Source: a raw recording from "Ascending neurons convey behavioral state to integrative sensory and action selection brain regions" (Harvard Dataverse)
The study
The authors screened ascending neurons, which project from the fly's ventral nerve cord to the brain, imaging their axons in the neck connective while tethered adult female Drosophila behaved on a spherical treadmill.

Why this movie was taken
It is one of 50 driver-line videos, collected to compare axon activity with behavior; lines label different neurons and are not controls for each other. SS40489 split-Gal4 drives OpGCaMP6f (cyan, calcium) and tdTomato (red, activity-independent); overlap looks whitish. Top: side camera, fly facing right, scale unknown. Bottom: two-photon cross-section of the connective, about 0.18 µm/pixel horizontally, vertical scale unknown. White outlines and magenta numbers are the authors' axon ROI marks and can hide axon. 300 frames at 30 frames/s, 0 to 9.97 s; the two-photon image updates only about 4.3 times/s and is held between. A CO2 puff from a needle in front of the fly lasts from 0.1 to 2.1 s (±0.2 s). This is a compressed, shrunk excerpt (175-185 s of a 190 s video), not dF/F: speckle can mask small changes, the fastest steps are barely resolved, and black or warped margins are probably padding or motion correction.

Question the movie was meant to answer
What does the fly do during and after the puff, and does fluorescence in the marked axons change with behavior or the puff?

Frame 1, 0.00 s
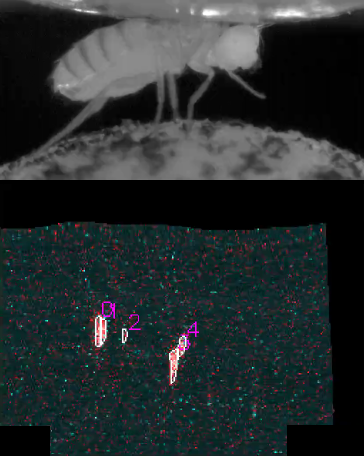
The fly's ventral nerve cord drives its legs and sends reports of their movement or posture back to the brain through ascending neurons, whose axons run through the neck connective. Here those axons are cut in cross-section as they pass through the neck. In other work, such neurons have been found to carry signals related to walking, resting, grooming or other actions, which could give the brain context for what it senses and which action to choose next. tdTomato shows where the labelled axons lie regardless of activity, while OpGCaMP6f brightens when spiking raises axonal calcium, with a lag set by sensor kinetics. The CO2 puff, due about 0.1 s from now, is probably an aversive stimulus and may provoke movement, so an axonal response could follow either the sensory event or the behavior it triggers.

Before the puff, the fly holds its body level, with several legs on the ball, a hind leg stretched far back and one foreleg apparently held forward, clear of the surface. One frame cannot separate a pause from a stride. tdTomato marks two axon clusters, ROIs 0/1 and 3/4, probably on opposite sides of the connective; ROI 2 is faint. OpGCaMP6f is not clearly prominent in any of them, though outlines hide part of the axons, so this serves only as a provisional baseline.

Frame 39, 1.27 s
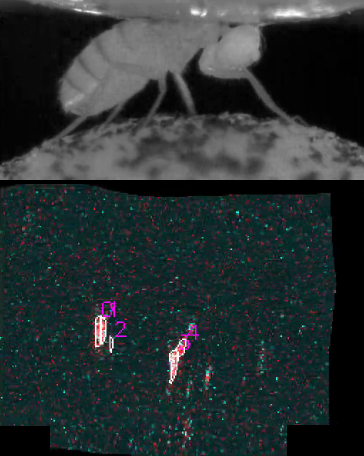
The fly rocks backward, forward and backward again in quick steps around the start of the puff, then stops with its legs planted while CO2 is probably still flowing. The ball rolls toward the head until 0.2 s, toward the tail to 0.4 s and toward the head again to about 0.65 s, each time by roughly half a body length, so the last steps are a retreat from the needle. A hind leg swings out behind the abdomen at 0.63 s; by 0.8 s it is down, the forelegs are stretched ahead and the abdomen is carried lower. Motor circuits in the nerve cord have evidently switched from stepping to holding posture, perhaps because of the puff, though backing had begun by its nominal onset and one stop cannot exclude a spontaneous pause. The ball keeps shaking by a small amount under the planted feet, so the stance is not slack.

The marked axons show no clear OpGCaMP6f rise across this switch, while tdTomato still marks both clusters. A small response could be lost in speckle. Faint unmarked streaks near ROIs 3/4 carry both markers, so they more likely reflect tissue shifting through the imaging plane than new calcium activity.

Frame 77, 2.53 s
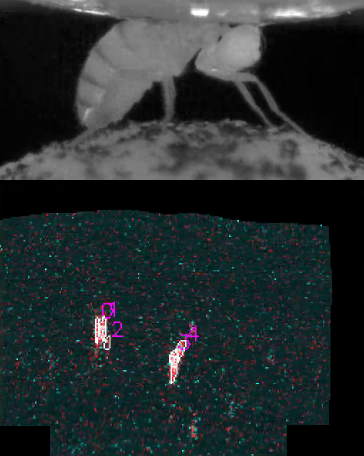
The fly's nerve cord holds the legs planted for about another second, through the end of the CO2 puff, then releases them into a backward movement. The abdomen is not still during this stance: near 1.7 s it curls down and is lifted again by about 1.9 s while the legs stay planted, so ventral abdominal muscles are driven without a step. The ball keeps trembling up and down under the feet. From 2.4 s the abdomen curls further, until its tip is at or near the surface, and by 2.53 s the ball has rolled toward the head, carrying the forelegs forward, with the middle legs nearly vertical. That direction means the fly pushes itself backward. Movement returns about 0.3 s after the nominal end of the puff, so CO2 may have sustained the pause and its removal released it, but one trial cannot show this.

OpGCaMP6f begins to strengthen in ROIs 3/4 from about 1.5 s, while tdTomato there does not, so this looks like a modest calcium rise rather than a shift in focus. It starts during the planted stance, before the backward movement. ROIs 0/1 vary too much to say whether they follow.

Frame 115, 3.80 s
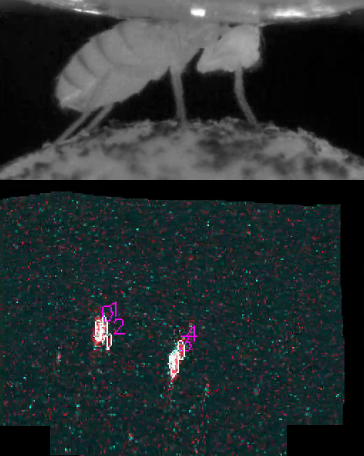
The fly's nerve cord completes a short backward push and settles into a new stance within about half a second, so the restart was a brief bout, not sustained walking. The ball rolls toward the head by about a third of a body length up to 2.9 s, then recoils slightly to 3.1 s. By 2.97 s the abdomen has uncurled and lifted clear of the ball, probably through relaxation of its ventral flexors and action of their antagonists, and both hind legs brace backward. The forelegs draw in beneath the head, with their last adjustments ending around 3.6 s; after that the feet stay planted while the ball bobs about seven times a second. A renewed pause well after the puff shows that stillness here does not require continuing CO2, which weakens the idea that its removal simply released walking.

OpGCaMP6f is higher in ROIs 3/4 by 3.57-3.80 s than at the start, by some 40% relative to tdTomato where no outline covers the axon, and tdTomato itself has not risen. ROIs 0/1 show a weaker and noisier change in the same direction. A rise while the fly stands braced could report posture or leg load, or a delayed effect of the backward push.

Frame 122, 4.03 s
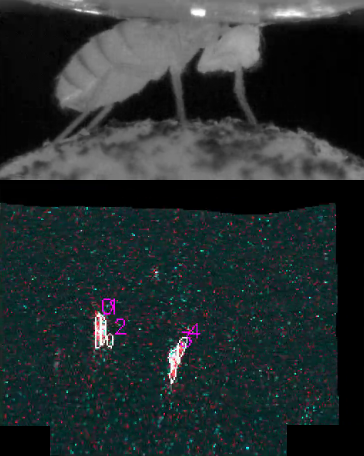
The fly's nerve cord keeps the legs in the same braced stance, with no step, grooming stroke or abdominal movement, although the ball goes on bobbing slightly under the feet. Holding this pose probably takes steady motor-neuron output to the leg muscles, supported by proprioceptive feedback, so stillness need not mean a silent nerve cord. It is now about two seconds since the nominal end of the puff.

The axons are sampled only once more, at 4.03 s. OpGCaMP6f stays high in ROIs 3/4 relative to tdTomato, and ROIs 0/1 are also brighter in it than at the start of the movie. The strengthening seen at 3.6-3.8 s therefore gains support as a sustained calcium signal rather than a brief flicker. The outlines change shape and a small spot carrying both markers appears elsewhere in the section, which fits tissue shift, motion correction or noise better than new spiking there.

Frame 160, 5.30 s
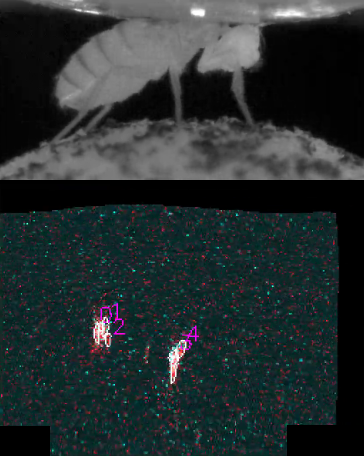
The fly's nerve cord keeps all visible feet planted, but the stance is not rigid: the legs creep slowly without a step. The middle and hind feet slide steadily rearward with the ball, by only a few percent of a body length in this interval, and by 5.1 s the foreleg is more bent. The ball also keeps bobbing about seven times a second while the holder above is still. Planted legs pushing on the ball could cause both, but passive ball drift or an unsteady air cushion could look similar. The abdomen stays raised, and no grooming or walking begins, now about three seconds beyond the nominal end of the puff.

OpGCaMP6f stays raised in ROIs 3/4 in every sample of this interval, while tdTomato there stays level, so calcium in these axons is probably being held up rather than decaying from a single burst. ROIs 0/1 are on average also raised, but unevenly. In other ascending neurons, activity accompanies the fly pushing down on the ball with all six legs (PMC6197219); these axons may carry a related load or posture signal. tdTomato spreads around ROIs 0/1 as the outlines change, and a faint streak with both markers lies between the clusters, which fits tissue shift or imperfect registration.

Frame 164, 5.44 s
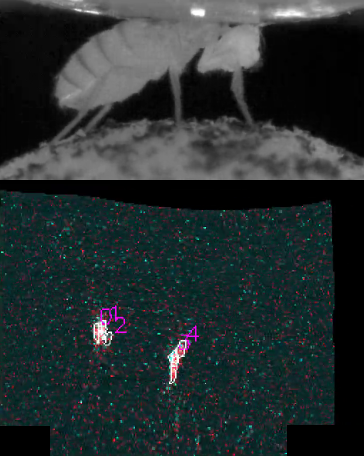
The fly's nerve cord holds the slowly creeping stance without adding a step, grooming stroke or abdominal movement. All visible feet stay planted for this 0.13 s, so the creep has not grown into walking, and the ball still bobs slightly. The legs probably remain under steady drive against the load of the ball.

The axons are sampled anew only at 5.44 s. OpGCaMP6f does not rise further, but remains above its level at the start of the movie in both clusters. tdTomato is now more compact around ROIs 0/1, and the faint streak between the clusters is gone, while the whole section's margin has warped differently. The activity-independent marker changing along with the registration, in a fly taking no step, strengthens the earlier reading that these particular changes come from tissue shift or motion correction rather than spiking. They do not explain the raised OpGCaMP6f in ROIs 3/4, which has lasted through several such shifts.

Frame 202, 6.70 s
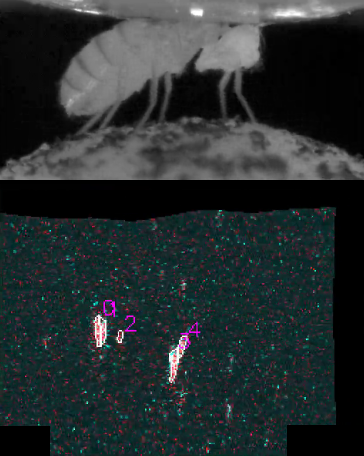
The fly's nerve cord ends the long pause and starts a second bout, about four seconds after the nominal end of the puff. The planted legs begin to give from about 6.0 s, a hind leg is lifted at 6.20 s and a foreleg swings clear of the ball at 6.40 s, so this is stepping, not a readjustment. The ball rolls toward the tail until 6.43 s, which is forward walking over about a third of a body length, then back toward the head to 6.6 s and briefly tailward again. The abdomen curls down strongly, its tip near the surface at 6.4 s, almost as far as at 2.5 s, and is raised again by 6.7 s. The long delay makes a direct response to CO2 unlikely; spontaneous motor drive is probably enough.

OpGCaMP6f in ROIs 3/4 was already raised before this onset and stays so through it, with tdTomato level, so the signal neither waits for stepping nor ends with it. ROIs 0/1 show at most a small change. ROI 2's outline moves away from ROIs 0/1 as the bout begins and faint streaks carrying both markers appear, which fits tissue deformation. Margins and outlines had already shifted by 5.87 s with no step, so leg movement alone does not explain them.

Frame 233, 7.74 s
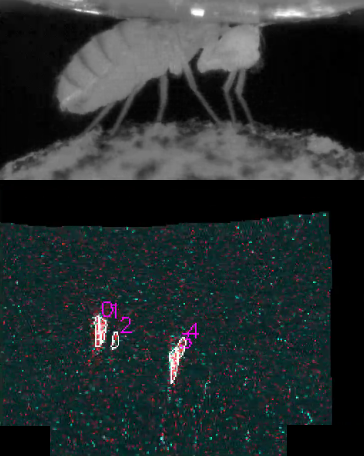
The fly's nerve cord turns the second bout into a fast backward run of steps, a short forward correction, then a stop. From 6.77 to 6.97 s the ball spins toward the head by more than half a body length: a hind leg is thrown back, at 6.87 s one foreleg is lifted while a middle leg plants ahead, and the planted feet are carried forward with the ball. From 7.0 s the ball rolls tailward; by 7.04 s the forelegs are drawn back, bringing their feet close to the middle leg's, and at 7.20 s a foreleg is extended clear of the ball. These alternating lifted and planted legs fit swing and stance phases. By 7.40 s both forelegs are down and stepping has ended, leaving only a slow tailward settling of the ball. Its bobbing has also ended, so the fly is probably no longer pressing on it in the same way, although a change in the ball's air cushion could do this too.

OpGCaMP6f in ROIs 3/4 remains above its starting level through 7.53 s, with tdTomato level, but neither cluster shows an added peak at the fastest steps. These axons therefore do not simply report stepping speed, though a small signal could remain hidden.

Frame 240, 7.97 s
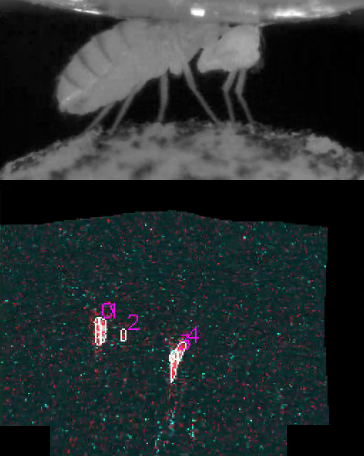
The fly's nerve cord holds the stance reached after the stepping bout: all visible feet stay planted and the abdomen and head keep their posture, while feet and ball settle rearward together by a couple of percent of a body length. Stepping has been off for about half a second, with no sign yet of grooming or another stride. Unlike the earlier pauses, the ball under the feet no longer bobs, so this is a quieter way of standing.

The axons are sampled anew only once, at about 7.77 s, some 0.4 s after both forelegs came down. OpGCaMP6f in ROIs 3/4 is lower there than in most samples since 3.6 s, while tdTomato is unchanged, so calcium may be starting to fall. One sample is not enough to be sure. ROI 2's outline shrinks and moves farther from ROIs 0/1, and streaks carrying both markers show up below ROIs 3/4, all in a fly taking no step. This again fits connective movement or registration better than new spiking.

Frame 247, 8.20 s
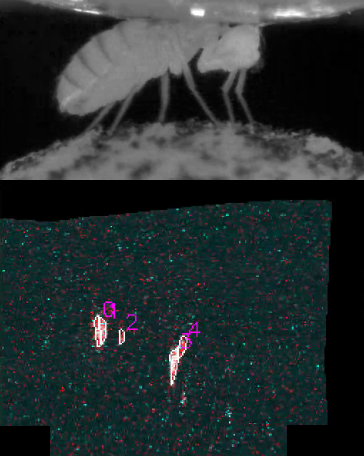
The fly's nerve cord keeps stepping switched off, so this pause has now lasted about 0.8 s. All visible feet stay planted, and head and abdomen hold their posture. The rearward slip of legs and ball has nearly stopped. The legs are probably held by tonic motor output with proprioceptive feedback, as in the earlier pauses, but without the bobbing of the ball.

The axons are sampled anew only at 8.00 s, about 0.6 s after both forelegs came down. OpGCaMP6f shows no new rise in ROIs 0/1 or 3/4, and in ROIs 3/4 it lies between its raised level and that at the start of the movie, so no strong delayed response to the stepping has appeared. ROI 2 now encloses some tdTomato, and the dual-marker streaks below ROIs 3/4 have changed place. Because tdTomato does not report activity, these changes fit tissue shift or registration better than spiking.

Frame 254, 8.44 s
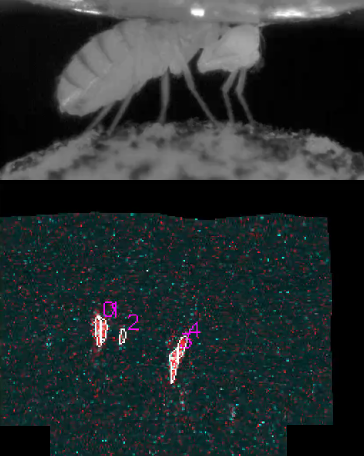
The fly's nerve cord keeps stepping off, so this pause now lasts about a second. All visible feet stay planted, the ball's pattern is nearly fixed, and head and abdomen hold their posture, with no sign of grooming or another stride. The legs are probably still under tonic support.

The axons are sampled anew only at 8.24 s, about 0.8 s after the forelegs came down. OpGCaMP6f in ROIs 3/4 has now dropped back to about its level at the start of the movie, and ROIs 0/1 are low as well, while tdTomato persists in both. A signal that lasted from roughly 3.6 to 7.5 s has therefore ended, not during stepping but as the fly settled into this quieter stance. Standing still is thus not what raised it. tdTomato is more visible within ROI 4 but has largely disappeared from ROI 2, while the section's margin warps again. These opposite changes in an activity-independent marker fit tissue shift, registration or noise. ROI 2 is too unreliable here to say whether its axon is active.

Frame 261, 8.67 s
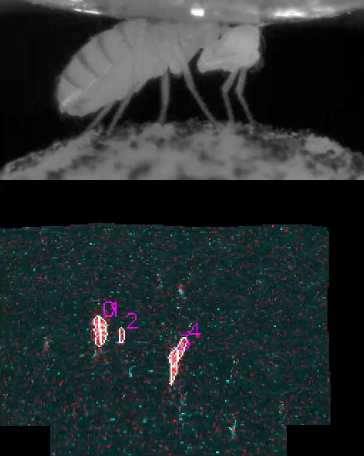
The fly's nerve cord still withholds stepping, about 1.3 s after both forelegs came down. All visible feet stay planted and head and abdomen hold their posture, so the legs are probably still under tonic support and this pause is already longer than the stepping bout before it.

The axons are sampled anew only at 8.47 s, and OpGCaMP6f again shows no clear rise in ROIs 0/1 or 3/4. Their interiors look slightly paler, but tdTomato is prominent there too and the outlines blend in, so this is not evidence of spiking. Faint unmarked spots, several carrying both markers, appear around the clusters as the margin shifts, which fits a change in imaged depth or registration. One small streak between the clusters is mainly OpGCaMP6f. It could be calcium in a thin neurite, but autofluorescence or noise is as likely from one sample. ROI 2 seems to regain a little tdTomato, confirming how unreliable its signal is.

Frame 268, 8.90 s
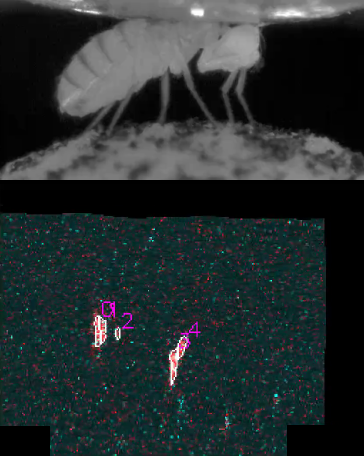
The fly's nerve cord keeps the same braced stance, now about 1.5 s after both forelegs came down. Every visible foot stays planted, the ball's pattern is fixed, and head and abdomen do not move, so postural support probably continues with no sign of another stride or of grooming.

The axons are sampled anew only at 8.70 s, and OpGCaMP6f again shows no clear rise in ROIs 0/1 or 3/4, where tdTomato persists. The mainly OpGCaMP6f streak between the clusters is gone, so it gains no support as calcium in a neurite, although a brief signal could have decayed. ROI 2's outline shrinks and its slight tdTomato is lost, again arguing against reading activity there. By contrast, a dual-marker streak beyond ROIs 3/4 reappears, displaced roughly as the section's margin is. It is therefore probably a real dim structure, such as a weakly labelled neurite or autofluorescent tissue, that was imperfectly registered, rather than random noise or new spiking.

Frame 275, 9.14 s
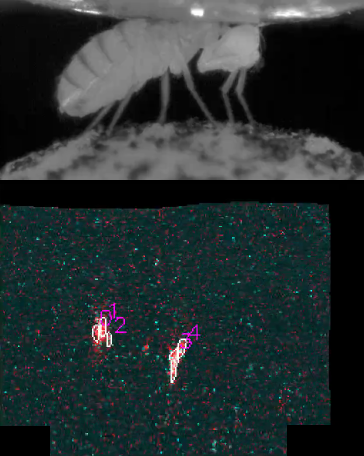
The fly's nerve cord still withholds stepping, now about 1.7 s after both forelegs came down. Every visible foot stays planted, and the head, abdomen and ball do not move, so tonic support of the legs probably continues.

The axons are sampled anew only at about 8.94 s, and OpGCaMP6f shows no clear rise in ROIs 0/1 or 3/4. tdTomato, however, now spreads beyond the outlines of ROIs 0/1, and a small spot, mostly tdTomato with a little OpGCaMP6f, appears between the clusters. A similar pairing was seen near 5.3 s, also in a standing fly. Its return suggests that the connective shifts to a similar depth or alignment, perhaps through slow internal movement, bringing a thin labelled neurite into the plane; noise is a less likely cause. Because tdTomato does not report activity, neither change indicates spiking. ROI 2's outline now sits against ROIs 0/1, so any signal in it could come from their axons.

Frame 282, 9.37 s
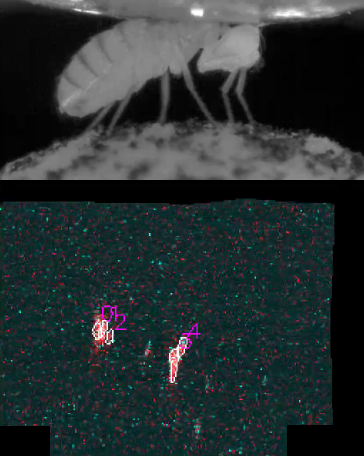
The fly's nerve cord still withholds stepping, now about 2 s after both forelegs came down. Every visible foot stays planted, and the head, abdomen and ball do not move, so tonic support of the legs probably continues.

The axons are sampled anew only at 9.17 s, and OpGCaMP6f shows no clear rise in ROIs 0/1 or 3/4, where tdTomato is strong inside and just beyond the outlines. The spot between the clusters stays in place but becomes a short streak with more OpGCaMP6f and about the same tdTomato. Its presence in two successive samples makes a real thin neurite or autofluorescent structure more likely than I allowed at 8.90 s. Its changed marker balance could reflect calcium, but so dim a structure gives few photons, and dual-marker streaks also reappear below ROIs 3/4 as the section shifts, so altered imaging depth or noise is at least as likely. No behavioral change accompanies it.

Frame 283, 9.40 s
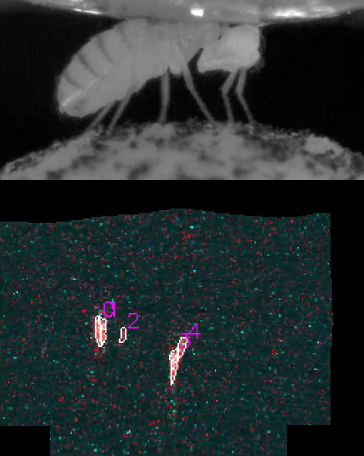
The fly's nerve cord still holds the legs in the same stance: nothing in the legs, head, abdomen or ball moves over this single 0.03 s step, about 2 s after stepping ended.

The axons, however, are sampled anew at 9.40 s, and OpGCaMP6f shows no clear rise in ROIs 0/1 or 3/4. tdTomato, which spread beyond ROIs 0/1 at 9.37 s, is again mostly confined to their outlines, and the streak between the clusters has vanished in both markers. A fall in calcium could dim OpGCaMP6f but would not remove tdTomato, so the streak more likely left the imaged plane or was displaced by registration than stopped spiking. The spread and the streak also disappeared together near 5.4 s, which strengthens the idea that the connective alternates between depths or alignments. ROI 2, now clear of ROIs 0/1, encloses almost no signal, so it still gives no reliable activity readout.

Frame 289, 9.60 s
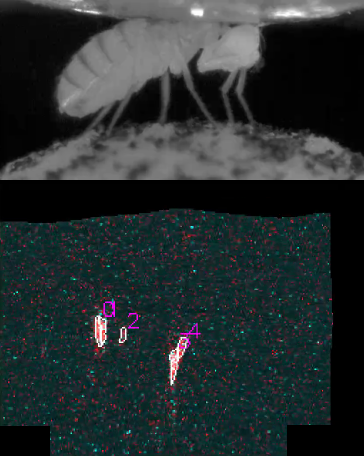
The fly's nerve cord keeps the legs in the same stance, now about 2.2 s after both forelegs came down. Every visible foot stays planted, the ball's pattern is fixed, and neither head nor abdomen moves, so no stride, grooming stroke or abdominal bend begins. Such steadiness fits continued tonic drive to the leg muscles, probably trimmed by proprioceptive feedback, although muscle activity itself is not recorded and the tether carries the body's weight in part.

The axons are not sampled again: the image taken at 9.40 s is held throughout, including its tdTomato in ROIs 0/1 and 3/4 and the nearly empty ROI 2. The unchanged OpGCaMP6f is therefore not evidence that calcium stayed flat over these 0.2 s, and the idea that the connective alternates between depths is neither supported nor weakened.

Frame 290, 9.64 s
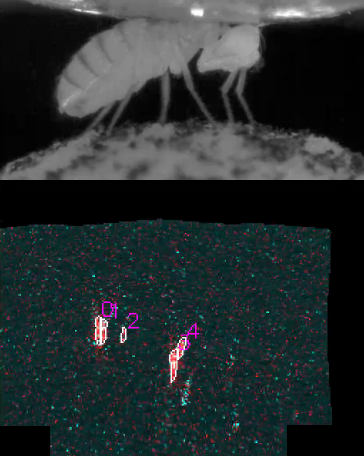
The fly's nerve cord still withholds stepping, about 2.2 s after both forelegs came down: the legs, head, abdomen and ball do not move over this 0.03 s step, so postural support probably continues.

The axons are sampled anew at 9.64 s, and OpGCaMP6f shows no clear rise in ROIs 0/1 or 3/4, where tdTomato persists, so this quiet stance goes with low activity here, unlike the braced stance near 4-6 s. A streak beside and below ROIs 3/4 reappears, richer in OpGCaMP6f but pale enough to include tdTomato, with a fainter spot farther out. Both come up as the section's margin warps, so a dim neurite or autofluorescent tissue re-entering the plane is likelier than spiking, though calcium in a thin neurite cannot be excluded. The streak between the clusters does not return with them, so my picture of a connective alternating between two depths was too simple; its parts probably shift more variably. ROI 2 remains nearly empty.

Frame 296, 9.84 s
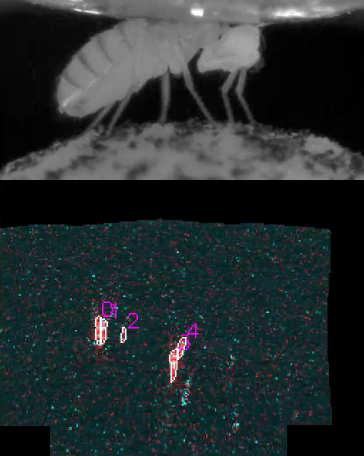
The fly's nerve cord still withholds stepping, about 2.4 s after both forelegs came down. Every visible foot stays planted, and the head, abdomen and ball do not move, so tonic support of the legs probably continues. This pause is now nearly as long as the one that ended spontaneously between 6.07 and 6.27 s, but it is a different kind of standing. During that earlier pause the planted legs crept steadily and the ball bobbed beneath them, whereas neither is visible over this interval. Stillness broken by short bouts, well after the CO2 has stopped, fits spontaneous switching of motor drive better than a lasting effect of the puff, although two pauses are too few to establish a pattern.

The axons are not sampled again: the image from 9.64 s is held, including the streak below ROIs 3/4. Its persistence therefore does not confirm a real neurite, and the unchanged OpGCaMP6f says nothing about calcium over these 0.2 s.

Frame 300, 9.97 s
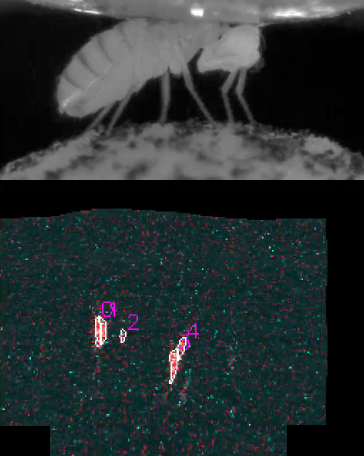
The fly's nerve cord still withholds stepping as the excerpt ends, about 2.6 s after both forelegs came down, with feet, head, abdomen and ball all in place. This pause now roughly matches the earlier one without a new bout, which gives no hint of a regular timer.

The axons are sampled anew at 9.87 s, and OpGCaMP6f shows no clear rise in ROIs 0/1 or 3/4, where tdTomato persists. The streak below ROIs 3/4 loses most of its OpGCaMP6f but stays faintly visible, and the spot farther out fades as the section's margin warps. Tissue shift remains likelier than falling calcium, though a thin neurite's decaying signal could look similar. ROI 2 is still nearly empty.

Across the excerpt, no step or puff edge is matched by a sharp response in the marked axons. ROIs 3/4, and less surely 0/1, instead carry a slow signal: OpGCaMP6f strengthened from about 1.5 s, stayed up through the braced stance and the second bout, and was back down by about 8.2 s. It overlaps the period when the ball trembled under the legs, so it may report leg load or posture, but one trial cannot show this.

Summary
The fly's ventral nerve cord switches its legs between stepping and postural support, and ascending neurons carry reports of such states through the neck to the brain. Around puff onset the fly rocked backward, forward and backward, stopping by 0.8 s. It stood while CO2 probably flowed, curling its abdomen once near 1.7 s without a step. From 2.4 s it curled the abdomen further and pushed itself backward until 2.9 s, then stood again, with the planted feet creeping slowly rearward. A second bout from about 6.2 s went forward, briefly back and forward, then fast backward and forward again, with both forelegs down by 7.40 s. The fly then stood to 9.97 s, apart from a small rearward settling. The ball trembled under the feet in the first two pauses but not in the last.

tdTomato stayed level in both axon clusters. OpGCaMP6f strengthened in ROIs 3/4 from about 1.5 s, stayed high from about 3.6 to 7.5 s, and was back near its starting level by 8.2 s. ROIs 0/1 changed the same way, more weakly and less steadily. Most signals that changed elsewhere involved both markers, pointing to tissue shift or registration.

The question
The movie answers the behavioral part clearly for this trial: the fly stops early in the puff, makes a short backward push at 2.4-2.9 s, pauses, steps at 6.2-7.4 s, then stands. It cannot show that CO2 caused the stop or its end caused the restart, since similar pauses occur without CO2.

The axon part is answered partly. Fluorescence does change: OpGCaMP6f relative to tdTomato rose by roughly 40% in ROIs 3/4 where no outline covers the axon, in this compressed display. The rise follows neither the puff nor stepping simply, because it began in a planted stance during the puff, outlasted it by about five seconds, spanned the second bout and ended in another stance. Its true size needs raw data, and one trial cannot establish its cause. ROI 2 is uninterpretable.

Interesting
1. The raised OpGCaMP6f overlaps the time when the ball shook beneath the legs, at about seven times a second from 3 to 6 s; both were absent in the last pause. These axons may report leg load or pressing on the ball, as described for other ascending neurons active when flies push down with all six legs (PMC6197219). Moderate confidence in the rise, low in its meaning, because an unsteady air cushion could also shake the ball. Recording leg force and ball height over many trials, with leg proprioceptors silenced, could test this.

2. The abdomen curled down with both restarts, near 2.5 and 6.4 s, and once near 1.7 s without a step. Abdominal flexion may therefore be coupled to restarting yet able to occur alone. Low confidence from three events. Many CO2 and air-puff trials with pose tracking would tell.

3. ROI 2's outline lies against ROIs 0/1 in most samples of the first two pauses, moves away during much of both bouts, and approaches again near 9 s with no step. Posture, neck muscles or gut may shift the connective. Moderate confidence in displacement, low in its source. Fast volumetric tdTomato imaging with neck cameras could test this.

